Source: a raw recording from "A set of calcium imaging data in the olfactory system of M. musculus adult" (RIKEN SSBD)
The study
In vivo two-photon calcium imaging of the adult mouse olfactory system, from sensory neurons to mitral/tufted cells, comparing activity during nasal airflow (natural breathing, artificial sniffing or continuous flow) and during odors at several dilutions.

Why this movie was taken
It is one odor recording of that collection, octylamine 1:100 (dilution inferred from the file name), in a living tracheotomized mouse with artificial sniffing, one cycle per 0.6 s (inferred). GCaMP3 (brighter when calcium rises) is in mitral/tufted cells, probably dendrites in glomeruli (inferred); exact genotype not given. Both panels show the same 509 x 509 µm field. Left: fluorescence in gray, lightly smoothed. Right: dF/F against the mean of 48-53 s, blurred: black no change, red +30%, yellow +80%, white +150% or more, blue -25%, cyan -50%. 88 frames, 0.429 s apart, 3-frame running mean, covering 39.9 to 77.3 s of an 81 s recording. Odor times were not recorded; onset near 55 s is inferred from signal timing in sampled trials of the series, offset unknown. No motion or bleaching correction; sniffs are not resolved, and fast flicker or banding may be aliasing.

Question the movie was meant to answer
Does fluorescence change around the inferred odor time, and if so where, in which direction and for how long?

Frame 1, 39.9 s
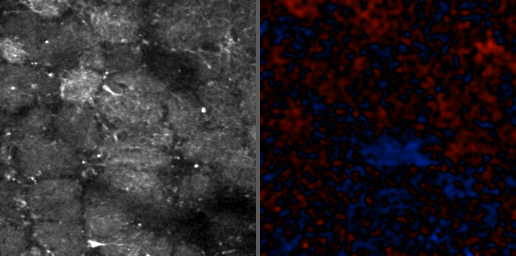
The mitral and tufted cells of this olfactory bulb are at rest with respect to the odor, about 15 s before its inferred onset, yet their calcium is not perfectly steady. Their GCaMP3-filled dendritic tufts probably make up the rounded patches of neuropil, roughly 70-120 µm across and separated by dimmer borders, which fit glomeruli. Bright tapering bodies with a process are probably tufted cells near the glomeruli; the broad dark bands may be vessels or their shadows.

In the mouse, each glomerulus collects axons from sensory neurons expressing one odorant receptor. Those axons release glutamate onto the tufts, while periglomerular and short-axon cells shape or suppress the output. Airflow alone can drive sensory neurons, partly mechanically, so artificial sniffing may supply a rhythmic background. Octylamine will test which glomeruli add excitation to that background and which lose activity.

Most of the field lies close to its 48-53 s level, with weak, patchy deviations. One glomerulus-sized area near the center is modestly dimmer than it will be in that reference window. Its striped texture suggests fluctuating, perhaps sniff-coupled calcium caught line by line, so aliasing could explain the dip as well as a real slow drift in activity.

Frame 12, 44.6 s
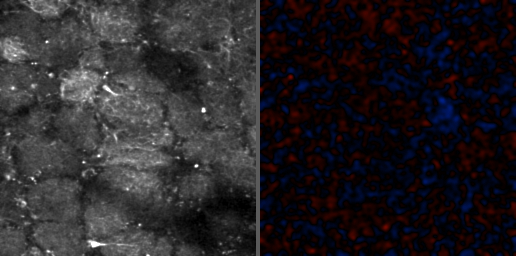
Before odor, a glomerulus-sized group of mitral/tufted dendrites near the lateral edge of the imaged field, on the side with the fine branching processes, passes through a weak spontaneous calcium rise. GCaMP3 is slightly raised there by 40.8 s, climbs to about 10-15% above reference at 42.9-43.3 s, with only the very edge of the field approaching 30%, then fades almost to reference by 44.6 s. Neighboring neuropil stays near or slightly below its reference level, so this is not a field-wide rise.

A likely source is a short bout of tuft excitation, from airflow-driven sensory input or bursts of external tufted cells, which in other work can synchronize a glomerulus. Its several-second course is slower than the roughly 1.5 s beat expected from the inferred sniff and frame rates, but irregular sniff sampling or tissue movement could still contribute.

The central dip was gone by 40.8 s, which argues against the slow drift I proposed. Odor responses must exceed such transients.

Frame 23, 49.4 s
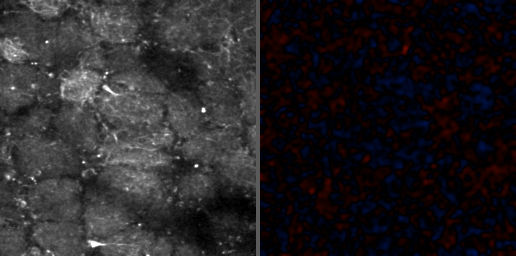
Baseline activity continues, with no sustained excitation yet. One glomerulus-sized tuft group, between the large central glomerulus and the lateral edge, holds calcium about 3-5% below its reference level. The dip began near 41.6 s, waxes and wanes, is deepest at 44.6 and 46.8-47.6 s, and ends by 48.9 s; the group is then about 2% above reference at 49.4 s. Lasting some 7 s, it could reflect weaker sensory drive or periglomerular inhibition, but because the reference is 48-53 s, it may equally mean that this glomerulus has just become slightly more active.

Faster, weak swings occur elsewhere. A glomerulus near the upper edge is above reference at 46.3 and 47.6 s but below it at 45.5 and 48.5 s, and the striped glomerulus just below the large central one cycles by about 3% every 1.5 s. This spacing matches the expected beat, so it is probably undersampled sniff-locked calcium or respiratory movement.

The near-flat map at 49.4 s partly reflects its place inside the reference window.

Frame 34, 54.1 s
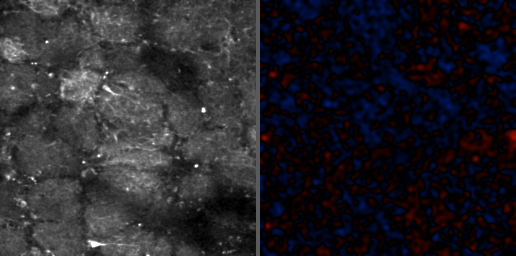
The mitral and tufted cells still show only weak baseline fluctuations, with no clear odor response. Tuft calcium in the large central glomeruli is about 3% above reference at 51.1 s, falls 3-5% below it from 51.9 to 53.6 s and is patchily recovering at 54.1 s. A glomerulus near the upper edge is also raised at 51.1 s and low at 51.9 s, so the tufts may share a brief loss of airflow-driven input or a bout of inhibition. The central dip outlasts half of a 1.5 s beat, weakening my earlier explanation by sniff aliasing alone. Slight tissue movement could contribute, since a thin raised strip borders the dip beside the dark band.

At 54.1 s a small ring-like tuft group toward the lateral edge, and a spot at that edge, rise weakly. They occupy the same place as the spontaneous rise of 42.9-43.3 s and are smaller, so another spontaneous bout in that glomerulus is more likely than the first odor-driven input. Only persistence would distinguish them.

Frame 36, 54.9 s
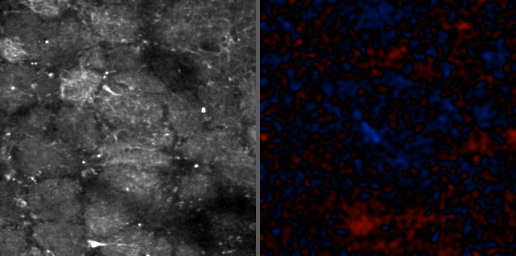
A first candidate odor excitation emerges, but it is weak: the tufts of a glomerulus just above the bright tapering, probably tufted, cell at the lower edge gain calcium quickly. They are near reference at 54.1-54.5 s and about 8% up at 54.9 s, brighter in their core, with a weaker rise in neighboring neuropil. A step within one frame near the inferred onset fits glutamate arriving from octylamine-sensitive sensory axons, yet a lone glomerulus rising this little could also be bursting spontaneously.

The ring-like lateral group strengthens slightly at 54.5 s and persists at 54.9 s at about 5%, still smaller than its own spontaneous rise.

Central tufts stay within about 3% of reference, so the recovery from the pre-odor dip largely holds. An oblique streak there, next to fine processes, keeps deepening to about −10%. Because its decline began before the inferred onset, odor-evoked lateral inhibition is unlikely; the narrow streak could be one dendrite or slight local movement.

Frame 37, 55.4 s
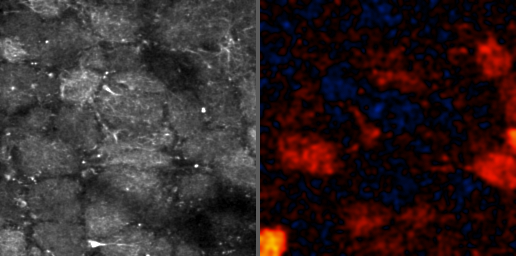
The odor response now appears: within one frame, several separate glomeruli gain tuft calcium together, the pattern expected when octylamine-sensitive axons release glutamate onto mitral/tufted dendrites. The strongest, in the corner opposite the branching processes, goes from near reference to about 60%. A spot at the lateral edge reaches roughly 35%. The large glomerulus below it, one around the branching processes and one across the field each reach about 20%. Their sharp borders and blank neighbors fit receptor-specific input and argue against movement. The running mean includes the next frame, so the jump may be slightly later and larger.

The central oblique streak switches from low to raised as a forked process brightens beside it, supporting a single neuron's dendrite, though a focus shift could contribute. Central tufts and the bright round glomerulus stay weakly low; inhibition or reduced input is possible, but unproven.

Of my 54.9 s candidates, the glomerulus above the tapering cell keeps rising, to about 12%, and joins the response; the ring-like group does not grow, as expected of a spontaneous bout.

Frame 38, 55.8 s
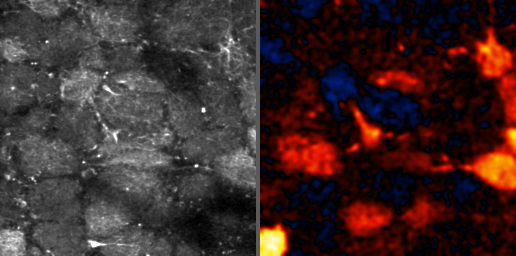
Octylamine-driven excitation is building in the same glomeruli and reaching individual neurites. Tuft calcium in the corner glomerulus passes 100%, the large lateral-edge glomerulus reaches about 50-60%, and the one around the branching processes 40-50%. The two glomeruli near the lower edge climb to about 20-30%, and the one across the field from 18 to 27%. Amplitudes differ several-fold, so input strength probably differs among receptor channels, but most climb on the same schedule. The running mean can stretch an abrupt rise over three frames, and these ramps fit one nearly synchronous jump.

The forked cell and its oblique process now brighten together in the fluorescence itself, strengthening the single-neuron reading over a focus shift. A thin process running from the lateral glomerulus toward the center also gains calcium, probably as spikes spread along a neurite.

The round glomerulus and its large central neighbor are more uniformly low, but only by 5-8%. Loss of background glutamate drive or periglomerular and short-axon inhibition may be adding to the pre-odor central dip.

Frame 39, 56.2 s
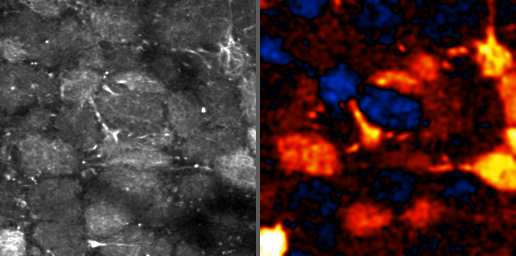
Octylamine-driven excitation is still growing in the strongest glomeruli while neighboring ones are suppressed more clearly. Tuft calcium reaches about 150% or more in the corner glomerulus and 70-80% around the branching processes, whose branches stand out in the fluorescence. The glomerulus across the field also rises further, to about 37%, and the two near the lower edge approach 25-30%.

A rounded patch inside the dark band newly rises past 30%. It may be a late-recruited glomerulus under a vessel shadow; because the detector offset was not subtracted, dF/F in so dim a place is probably understated rather than exaggerated.

The round glomerulus falls to about −13% and the large central tufts to −9%, and weaker dips appear in glomeruli toward the upper and opposite edges, whereas the striped glomerulus below the central one is briefly raised by about 8%. The central dip stops sharply at a strengthening arc of excited neuropil, probably a separate glomerulus, which argues against tissue movement. Deepening alongside excitation could mean inhibition, but in another study suppressed mitral/tufted calcium was nearly always matched by reduced glutamate input [PMC8059884], so lost background drive is at least as likely.

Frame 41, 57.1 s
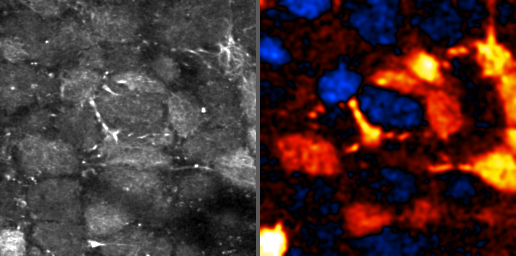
A second, slower wave of octylamine-driven excitation is recruiting glomeruli while the first wave levels off. Tuft calcium in the patch within the dark band climbs from roughly 35% to 100%, and the patch now appears as a rounded glomerulus in the fluorescence itself, supporting the late-recruitment reading. An oval glomerulus on the lateral side of the suppressed central one also rises, from about 10% to 30-35%. Both lag the 55.4 s wave by about a second, so their receptors probably bind octylamine more weakly or need odorant to build up over more sniffs; slower local excitation or disinhibition is also possible.

The branching-process glomerulus and the forked cell edge up slightly, while the more lateral of the two lower-edge glomeruli weakens.

Suppression broadens: the round glomerulus reaches about −18%, matched by glomeruli at the upper and opposite edges, while the central one barely changes. A glomerulus at the lower edge reverses from about 8% above reference at 55.8 s to 6% below, a brief excitation followed by suppression. This fits widening inhibition or reduced sensory drive.

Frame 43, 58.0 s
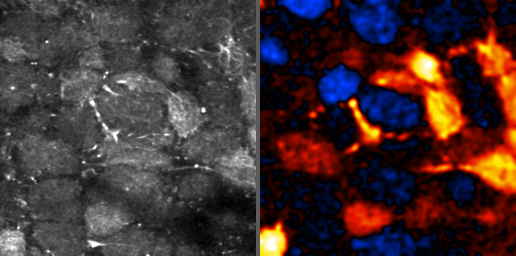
The octylamine response is now changing hands: the late oval glomerulus beside the suppressed central one is still gaining excitation while some first-wave glomeruli fade. Its tuft calcium doubles from about 35-40% to 70-80%, outlining the whole glomerulus in the fluorescence itself, so its drive is still building. Meanwhile the corner glomerulus slips from its peak, the branching-process one drops to about 50-60%, and the one across the field falls below 30%.

Opposite trends argue against bleaching or a simple odor offset. Receptor adaptation, or periglomerular feedback that reduces glutamate release from sensory axons, probably trims the early channels, though a focus shift could contribute locally.

The dark-band patch, the large lateral glomerulus and the forked cell largely hold, while the lateral glomerulus's thin process gains calcium farther toward the center, consistent with activity spreading along it.

Suppression persists in the round and central glomeruli and deepens in one near the upper edge, so inhibition or lost background drive outlasts the early excitatory peak.

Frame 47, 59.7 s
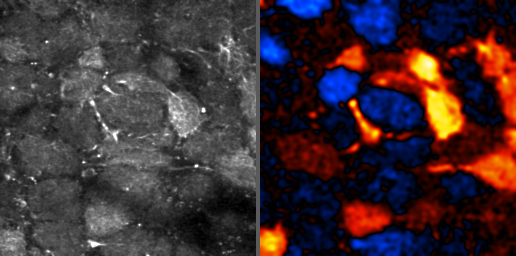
Octylamine is recruiting yet another channel while the first wave keeps fading. A small triangular glomerulus bordering the suppressed round one climbs from about 20% at 58.0 s to 45% by 59.7 s, mostly before 59.2 s, and now stands out in the fluorescence itself. It lags the first wave by about 2.5 s, so slow odorant build-up at a weakly tuned receptor or release from inhibition is likelier than a simple synaptic delay.

The oval glomerulus reaches roughly 80-90%, whereas the corner one falls to about 70%, the large lateral one to under 50% and the one across the field to about 10%. Ongoing late excitation makes removal of all odor drive unlikely, and favors channel-specific adaptation or feedback inhibition.

The forked cell is fading too, from about 77% to 61%, and the arc beside the central glomerulus weakens. Suppression deepens slightly in the round glomerulus and spreads into neuropil below the central one. The tapering, probably tufted, cell at the lower edge has also lost about 20% of its signal below the excited glomerulus, so it probably belongs to the suppressed glomerulus beside it. Inhibition or lost drive does not simply follow the early excitation.

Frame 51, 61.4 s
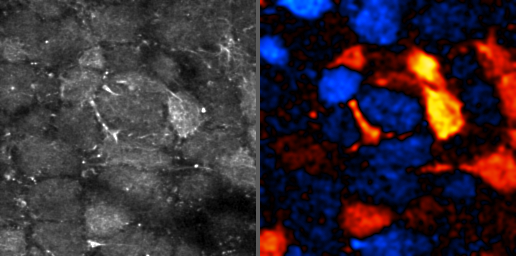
Octylamine recruitment has stopped, and the response is now slowly waning, with each glomerulus fading at its own rate. The corner glomerulus falls most, from about 70% to 40%, with no abrupt step. The large lateral and branching-process glomeruli slip to roughly 25-35%, and the one across the field is nearly back to reference. The late channels outlast them: the oval glomerulus and dark-band patch stay near 70-85% after losing only about a seventh of their signal, and the triangular one eases to about 30%. The forked cell continues to lose calcium, to about 50%.

GCaMP3 alone should clear faster than this, so some drive probably persists while adaptation or feedback trims it. Falling odorant concentration is also possible, since no channel is clearly rising any longer. In other work, adaptation to prolonged odor lay mainly before the sensory axon terminals [PMC4585128].

Suppression does not follow excitation down. It holds in the round glomerulus and strengthens in the neuropil below the central one, favoring sustained inhibition or lost background drive. Uncorrected bleaching may contribute to the faint, widespread lowering, but not to the sharply bounded dips.

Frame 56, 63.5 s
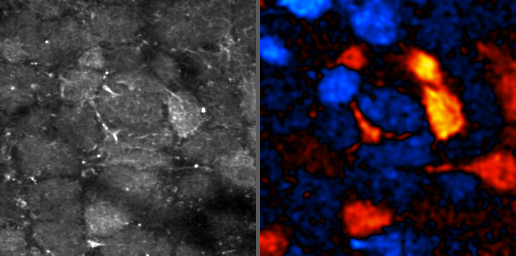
The octylamine response keeps decaying, and the late channels lose excitation as well. Tuft calcium in the oval glomerulus and the dark-band patch eases steadily to about 60-70%, while the triangular glomerulus falls just below 30%. The branching-process glomerulus drops from nearly 30% to about 10%, and the arc beside the central glomerulus fades almost to reference. By contrast, the large lateral glomerulus loses only a few percent and the brighter lower-edge one holds near 30%. This uneven, step-free decline fits channel-specific adaptation or feedback on persisting input, although slow odor clearance would also look gradual.

The forked cell's oblique process loses calcium, and the fine process running from its fork along the central glomerulus's lower border stays faint and beaded, about 10-15% above reference, so activity in this neuron is waning rather than spreading.

The round, upper-edge and central glomeruli all stay suppressed, at about −24%, −22 to −30% and −11%, and the striped glomerulus below the central one remains near −10%. Suppression is therefore sustained while excitation shrinks, so the two do not share one time course.

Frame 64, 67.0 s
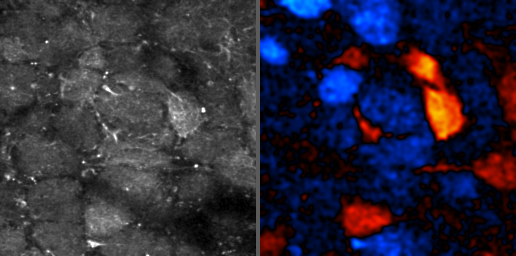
The octylamine response keeps waning smoothly, still without an off step, so the mitral and tufted cells probably receive shrinking but continuing excitation. Tuft calcium in the oval glomerulus and the dark-band patch eases to about 50%, while the triangular, corner and large lateral glomeruli slip to roughly 15%. The brighter lower-edge glomerulus declines least, holding near 25%, so its receptor channel hardly adapts. GCaMP3 typically clears within a second or so, so this slow loss probably reflects lingering odorant or adapting, feedback-limited input rather than the sensor alone.

The forked cell's oblique process narrows and weakens, and the fine process from its fork fades nearly to reference, favoring one neuron losing calcium. The lateral glomerulus's thin process is still raised but fades in proportion to its tufts, as expected if it is a neurite of the same cells.

Suppression shows no matching recovery: the round and upper-edge glomeruli hold, and the lower-edge dip deepens slightly. Sustained inhibition or reduced sensory drive still fits, with bleaching possibly adding to the diffuse lowering.

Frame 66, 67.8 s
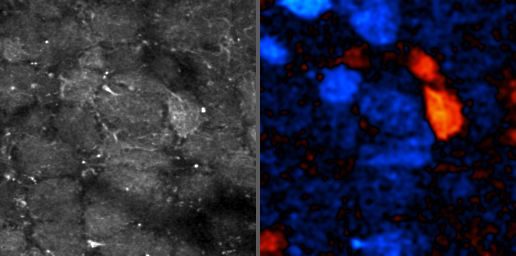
The sustained excitation now breaks off: several channels lose calcium together, the first off-like step in this response and probably the end of octylamine delivery, about 12 s after onset. Tuft calcium in the brighter lower-edge glomerulus, near 25% at 67.0 s, falls to about 10% by 67.4 s and just below reference by 67.8 s. The large lateral glomerulus reaches reference and the forked cell nearly does so. Such a drop fits loss of sensory input followed by GCaMP3 clearance; the running mean spreads a sharper step over three frames.

The lateral glomerulus's thin process fades with its tufts, again as one unit.

The dark-band patch has fallen to about 30% and is probably still mid-step. The oval glomerulus loses little, to about 45%, and the corner one even gains a few percent, to 20%, so residual odorant or slower local excitation may sustain these two. The round and upper-edge dips persist and the one below the central glomerulus deepens slightly, which suggests that suppression outlasts the odor drive.

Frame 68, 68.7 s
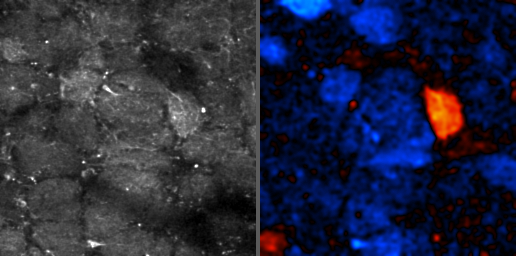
The octylamine off step now completes, leaving the oval glomerulus as the main excited one and pushing several early responders below reference. The dark-band patch loses its remaining tuft calcium, from about 30% to 13% at 68.3 s and almost to reference at 68.7 s. Its fall trails the other channels by at most one frame, so it was recruited late but lost its drive at the common offset. The oval glomerulus holds at 45-50% and the corner one near 20%, so local recurrent excitation or slowly released odorant may still drive them.

The large lateral glomerulus itself, excited until 67.4 s, is now about 14% below reference, and the branching-process and brighter lower-edge ones about 11% below. The forked cell drops to about −18%. These undershoots in formerly excited units fit post-excitatory suppression, such as afterhyperpolarization, recurrent inhibition or depressed sensory release; their simultaneous appearance in separate places makes a local focus shift unlikely.

Suppression eases in the round glomerulus, to about −16%, but holds at the upper and lower edges and below the central one, so inhibition or lost background drive is lifting unevenly.

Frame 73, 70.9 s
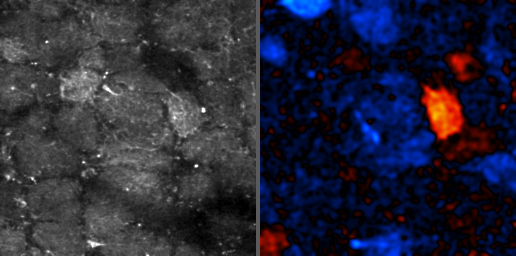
The suppressed glomeruli are now recovering, but at clearly different rates. Tuft calcium in the round glomerulus rises from about 16% below reference to within 5% of it by 70.9 s, roughly 3 s after the off step, and the dip below the central glomerulus shrinks more slowly. The upper-edge glomeruli barely recover. This staggered release fits inhibition waning separately in each channel, or airflow-driven input returning, and argues against bleaching as the main cause of the recovered dips.

Meanwhile, a small ring-like tuft group above the oval glomerulus, silent during odor, gains calcium, from about 5% at 69.1 s to over 20% by 70.9 s. This exceeds any pre-odor fluctuation of that group and the average spontaneous rises seen elsewhere, so a rebound or off response is likely. The lateral group that fluctuated before odor also rises, by about 7%. The oval glomerulus holds near 45-50%, so something still excites it.

The large lateral, branching-process and lower-edge glomeruli differ: the lower-edge one is back near reference while the other two stay below it. The forked cell's oblique process deepens to about −20% while its surroundings do not, favoring reduced firing in that neuron, though a focus shift remains possible.

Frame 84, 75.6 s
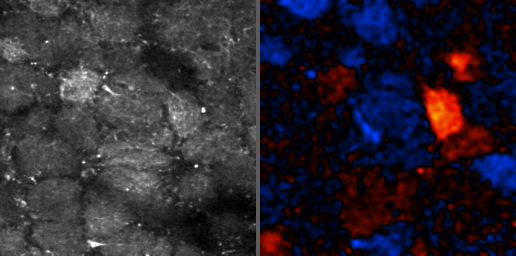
The bulb is settling into a patchy after-state, with some suppressed tufts rebounding and a few channels still excited about 8 s after the off step. Tuft calcium in the round glomerulus passes reference and stays about 7-10% above it from 73.4 s. Its triangular neighbor, excited during odor, goes from weakly raised to about 11% below. These opposite shifts fit rebound or disinhibition in one channel and post-excitatory suppression in the other, and the round one's overshoot is larger than its pre-odor fluctuations. The dip below the central glomerulus largely recovers, and neuropil farther below rises slightly, so bleaching is not dominating there.

The oval glomerulus declines slowly, from 45-50% to 35-40%, while the ring-like group above it grows past 30% and the lateral group stays about 10% up. This favors slow after-excitation, probably recurrent or from retained odorant; in other work some glomeruli show glutamate input that outlasts the odor [PMC8059884].

The upper- and lower-edge dips persist but have eased by a third to a half, the large lateral glomerulus stays near −14%, and the forked cell's process near −20%. Prolonged inhibition or reduced firing fits, though a lasting focus shift could mimic the last.

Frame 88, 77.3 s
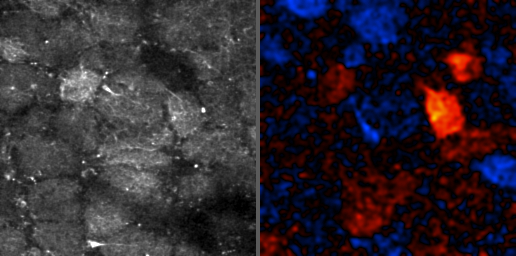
The bulb keeps drifting back toward baseline, but unevenly. Suppression in the central glomerulus weakens slightly, and the striped one below it returns from about −8% to reference between 76.4 and 77.3 s. The tufts farther below, already slightly raised, gain a little more in the brighter lower-edge glomerulus, to about 13%. Waning inhibition or returning airflow drive would fit. The striped glomerulus also cycled with the sniff beat before odor, so part of this last jump may be aliasing.

The corner glomerulus, the strongest early responder, slips from about 19% to 12%, a loss of roughly a third that could be a fluctuation rather than the end of its after-excitation. The oval glomerulus holds near 35-40% and the ring-like group near 30-35%, consistent with recurrent drive or retained odorant.

The forked cell's process stays low while neighboring tufts recover, again favoring a cell-specific change or local focus shift. Upper-edge dips also persist, as does the undershoot of the large lateral glomerulus at about −16%. Suppression thus outlasts the inferred odor period by about 10 s in some glomeruli, and full recovery is not seen.

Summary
In each glomerulus, sensory axons carrying one receptor type excite mitral/tufted dendrites, while periglomerular and short-axon cells can restrain them. From 39.9 to 54.9 s, tuft calcium fluctuated weakly and patchily, mostly within about 10%, probably with airflow-driven input and some sniff aliasing. At 55.4 s several separate glomeruli gained calcium together, and the corner one reached about 150% or more by 56.2 s. A forked cell and its process brightened with them. A second set, the dark-band patch and the oval glomerulus, rose mainly from 56.2 to 58.0 s, and the triangular one by 59.7 s. Meanwhile the round, upper-edge and opposite-edge glomeruli sank gradually to about −25 to −33%, and the central one to about −12%. Excitation then waned at channel-specific rates, consistent with adaptation, feedback inhibition or falling odorant. A common off step at 67.4-68.7 s, probably at odor end, took several early responders below reference. The round glomerulus recovered by about 71 s and slightly overshot, and a ring-like group silent during odor rose. At 77.3 s the oval glomerulus was still raised, while several others remained low.

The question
Yes: fluorescence changes at the inferred odor time, in both directions. Increases begin at 55.4 s in discrete glomeruli and neurites, spread by 59.7 s, and mostly end in the off step, about 12 s after onset; the oval glomerulus declines slowly from about 45-50% to 35-40% at 77.3 s. Decreases in the round, upper-edge and opposite-edge glomeruli are clear from 56.2-57.1 s, deepen until the off step and partly persist at 77.3 s. A weak central dip, under 5%, came before odor, so only its deepening fits odor. Two other octylamine trials of the same field repeat the map and its time course almost exactly, whereas their pre-odor fluctuations do not match, so a stimulus-locked response is well supported. Attribution to octylamine itself is weaker, because odor times were not recorded and no blank was compared.

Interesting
1. Recruitment is staggered by 1-2.5 s, yet the dark-band patch, recruited late, switches off almost with the early channels. Receptor affinity, odorant build-up or slow local circuits could set this order; slowly growing glutamate input occurs in weakly driven glomeruli in other work [PMC8059884]. The delays repeat across trials; their cause is uncertain. Vary dilution while imaging sensory-axon calcium or glutamate release.

2. The oval glomerulus stays 35-50% up for about 9 s after the off step, whereas the large lateral one, an early responder, drops to about −15%. Both repeat in the two other trials, which start again from baseline, so drift is unlikely. Recurrent after-excitation or retained odorant could sustain the first, and post-excitatory suppression the second. Record longer with blank trials and presynaptic imaging.

3. The round glomerulus is suppressed beside excited neighbors, then overshoots by about 10%, while the forked cell goes from nearly 90% to about −20%. Both are reproducible, but their mechanism is open. Local inhibition is one cause, yet suppressed mitral/tufted calcium has elsewhere been matched by reduced glutamate input [PMC8059884], so lost airflow-driven input is another. Compare glutamate and calcium in the same glomerulus, with local GABA-receptor block and airflow-only controls.

